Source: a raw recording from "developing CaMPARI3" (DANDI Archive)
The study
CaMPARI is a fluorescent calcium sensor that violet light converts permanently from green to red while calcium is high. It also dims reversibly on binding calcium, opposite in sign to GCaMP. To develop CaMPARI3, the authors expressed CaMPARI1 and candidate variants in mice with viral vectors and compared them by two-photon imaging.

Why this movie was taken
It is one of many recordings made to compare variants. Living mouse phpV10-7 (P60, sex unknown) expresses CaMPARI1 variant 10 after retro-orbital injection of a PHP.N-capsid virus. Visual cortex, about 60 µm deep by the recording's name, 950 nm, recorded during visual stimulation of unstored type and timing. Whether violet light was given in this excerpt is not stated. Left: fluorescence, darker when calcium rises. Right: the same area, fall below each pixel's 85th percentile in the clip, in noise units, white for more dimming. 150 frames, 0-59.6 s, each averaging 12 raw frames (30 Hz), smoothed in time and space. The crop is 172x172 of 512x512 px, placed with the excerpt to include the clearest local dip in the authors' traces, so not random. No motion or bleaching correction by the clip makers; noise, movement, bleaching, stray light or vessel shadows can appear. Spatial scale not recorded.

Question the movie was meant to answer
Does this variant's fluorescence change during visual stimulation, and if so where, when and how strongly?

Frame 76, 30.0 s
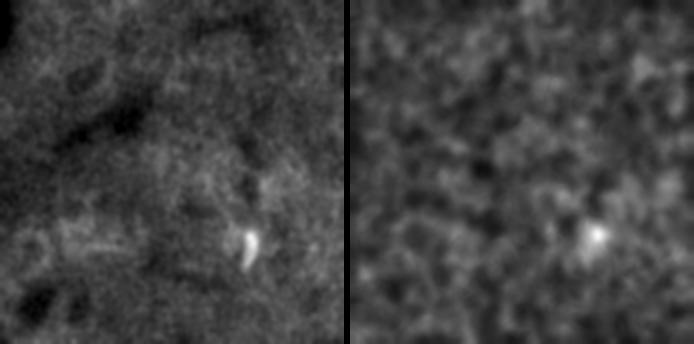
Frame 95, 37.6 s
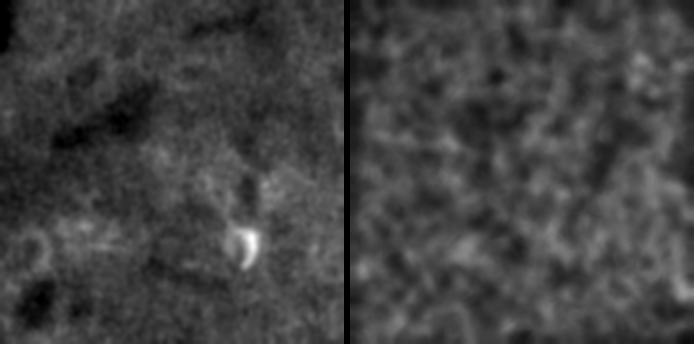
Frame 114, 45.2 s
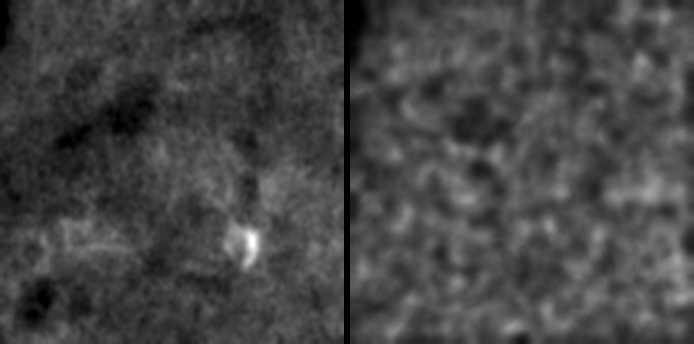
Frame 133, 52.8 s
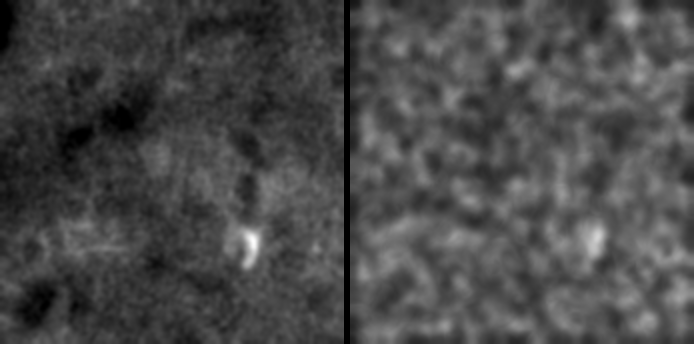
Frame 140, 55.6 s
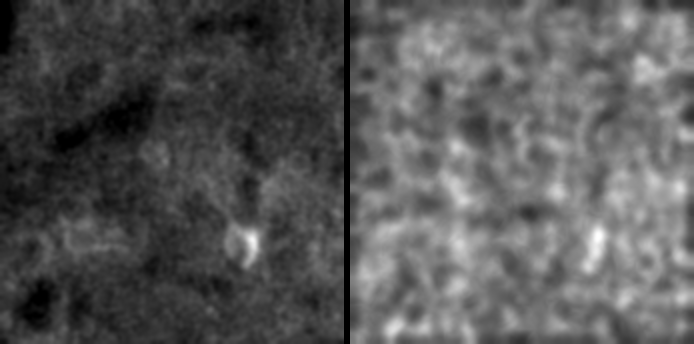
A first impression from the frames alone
The brightest cell dims two to three times more than neuropil, with different dip shapes from cycle to cycle. Frames: near 28-30.4 s both sides of the cell dim within about 2 s and recover by 34.8 s. From 45 s the cell reaches about 11% below its earlier level near 48.8 s and stays low to 51.6 s, while neuropil loses under 5% and begins to recover. The dip near 40 s is weaker. Known: calcium dims this sensor reversibly, so firing would give a fast fall and a slower return. Inference: unequal dips suggest different responses to different stimuli, and the plateau suggests prolonged firing. Blood absorption cannot easily single out one cell, but the changing crescent outline leaves depth movement as a real rival.

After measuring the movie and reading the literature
One neuron dims more than its surroundings
In one recording of a mouse's visual cortex, the brightest cell dims about twice as much as the tissue around it, most clearly in one of seven cycles of a slow rhythm of about 8 seconds shared by the whole field, which is expected of this calcium sensor in an active neuron, although no test here rules out small movements in depth.

CaMPARI dims when calcium rises, so an active neuron should darken and recover while its surroundings change less. The first reader saw this in the brightest cell, with dips of different shape.

Two decisive tests cannot be run. There is no structural label or z-stack to exclude depth movement, and about seven cycles without stimulus times cannot show stimulus locking or tuning.

What is seen is narrower than first claimed. The cell falls 6.7% near 30 s and 10.5% near 48 s, its ring 3.6% and 4.2%. It exceeds every one of 233 control patches in 3 of 7 cycles, strongly only at 48 s (z -7.0), and at 16 s it falls less than the ring. Because crop and moment were selected, I searched each trace for its largest fall: none of 29 non-overlapping controls matched the cell (-6.7% against -4.0%). The method found 29 of 29 injected 6% dips but 15 of 29 of 3%, so the smaller dips are uncertain.

Two parts of the reading weaken. The 48-52 s plateau is shared: cell/ring ratio stays 2.5 and the field dips again at 51.2 s, which removes the argument for prolonged firing. Unequal dips are real, varying more than in any control, but their size follows the field's (r 0.91, n = 7), so different stimulus preference is not shown.

An ordinary active neuron remains the best explanation (about 70%, inferred). Dip maps are confined to the cell and look like a scaling of its image. Four of five other selected movies hold a bright cell dipping beyond all local controls. Some bright cells stay flat, for example one at contrast 1.57 beside dipping cells at 1.36, so brightness alone does not make a cell dip. The 8 s grating protocol is inferred from recording length and an earlier paper; only one other movie has a strong 8 s field cycle.

Depth movement is the main rival (about 20%). Drift grows after 28 s, as does the cell's gain, and blur and width correlate moderately with its amplitude. Against it, blur changes sign between dips and field contrast hardly follows the cell. An offset could inflate the ratio but predicts about half the 48 s dip. Averaging and smoothing cannot create a dip in one cell, though they blur its timing.

No CaMPARI3 paper was found. PMC9871923 already reports CaMPARI1 dimming in mouse V1 neurons during gratings, some direction-dependent, median -0.105. What is left as new is one cell of one variant: a sensor check, not new biology.

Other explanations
1. Depth movement (about 20%). FOR: about 0.4 px slow lateral drift, mostly after 28 s, when the gain also rises; fitted amplitude correlates with blur (r 0.54) and crescent width (0.55), and two field PCs correlate with it (-0.48, 0.54; each under 5% of variance); crescent and paler side differ at 56 s; nuclear pixels dim differently in each dip (-10.2, -6.7, -2.3%). AGAINST: adding motion and blur hardly lowers the dip residuals, and blur changes sign between dips (-0.22, +0.19, +0.34); whole-field contrast barely follows the cell (r 0.17); the dip map is filled, not edge-shaped. These are indirect. Not excluded.

2. Optical offset diluting neuropil percentages (about 4% as whole cause). FOR: extrapolated brightness dependence predicts -3.7% at 30 s and -5.4% at 48 s; the -3.5% predicted at 56 s is most of the observed -5.2%. r 0.91 between cell and field dips fits a common scaling. AGAINST: observed -6.7 and -10.5%; equal slow decline in cell and ring (-7.8, -7.7%). It may inflate the ratio.

3. Blood absorption or vessel dilation (about 5%). May drive part of the field cycle, and a dark vessel-like gap lies beside the cell; a shadow would have to match the cell outline.

4. Bleaching or noise (about 1%) for the 48 s dip: 0 of 29 non-overlapping controls as deep, and it recovers. Noise is a live reading of the 8, 16, 23 and 40 s differences.

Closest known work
Nearest: PMC9871923 (opened). CaMPARI1 and CaMPARI2 in mouse V1, 950 nm, 30 Hz, 512x512, gratings in 8 directions for 4 s with 4 or 8 s grey, 5 repeats. SAME: some neurons dim during gratings, some differently by direction; median CaMPARI1 response -0.105, like the -10.5% dip here. DIFFERS: parent CaMPARI1 by local injection, not variant 10 by systemic PHP.N; layer 2/3, not 60 um; full repeats, drift and bleaching correction. Left as new: only that one variant-10 cell at 60 um can dim this way.

PMC6202339 (opened in passages): CaMPARI2 in mouse V1, 950 nm, 8 directions; narrowly and broadly tuned example cells, neuropil subtracted with factor 0.6. SAME: stimulus-dependent green changes in V1 somata. DIFFERS: sensor, 8 s blank.

PMC10570384 (opened in passages): CaMPARI2 photoconversion mapping, a PHP.N flex virus, and 4 s + 4 s gratings used with jGCaMP7s. DIFFERS: no CaMPARI1 variant dynamics in the passages read.

PMC7318612 (abstract only): z-motion artefacts and their correction, relevant to the main rival.

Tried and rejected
- Processing as cause: the 2-fold enlargement, 12-frame averaging, Gaussian smoothing and fixed contrast act alike on every pixel and cannot single out one cell at one time; smoothing blurs dip edges, so onset and shape are limited to about 1 s. The 85th-percentile right panel was not used. Excerpting can make the dip look typical when it was chosen as the clearest, and cuts the recording to about 7 cycles. No motion correction by the clip makers leaves depth movement open.
- Saturation: up to 220 display pixels (about 55 of 123 crescent pixels) clip early, 0-27 after 28 s in sampled frames; unsaturated pixels agree at 30 and 48 s.
- Offset dilution as full cause of the 48 s dip: insufficient.
- Cell-specific plateau: rejected.
- Crescent width or length and nuclear pixels as focus tests: inconclusive.
- Folding by direction: impossible. Per-trial values on the inferred stimulus phase were inconsistent, the seventh being +3.7%, so the phase is approximate.
- Null patches in other movies include active cells, e.g. one bright cell at -8.3% was not counted because the null reached -8.3%.

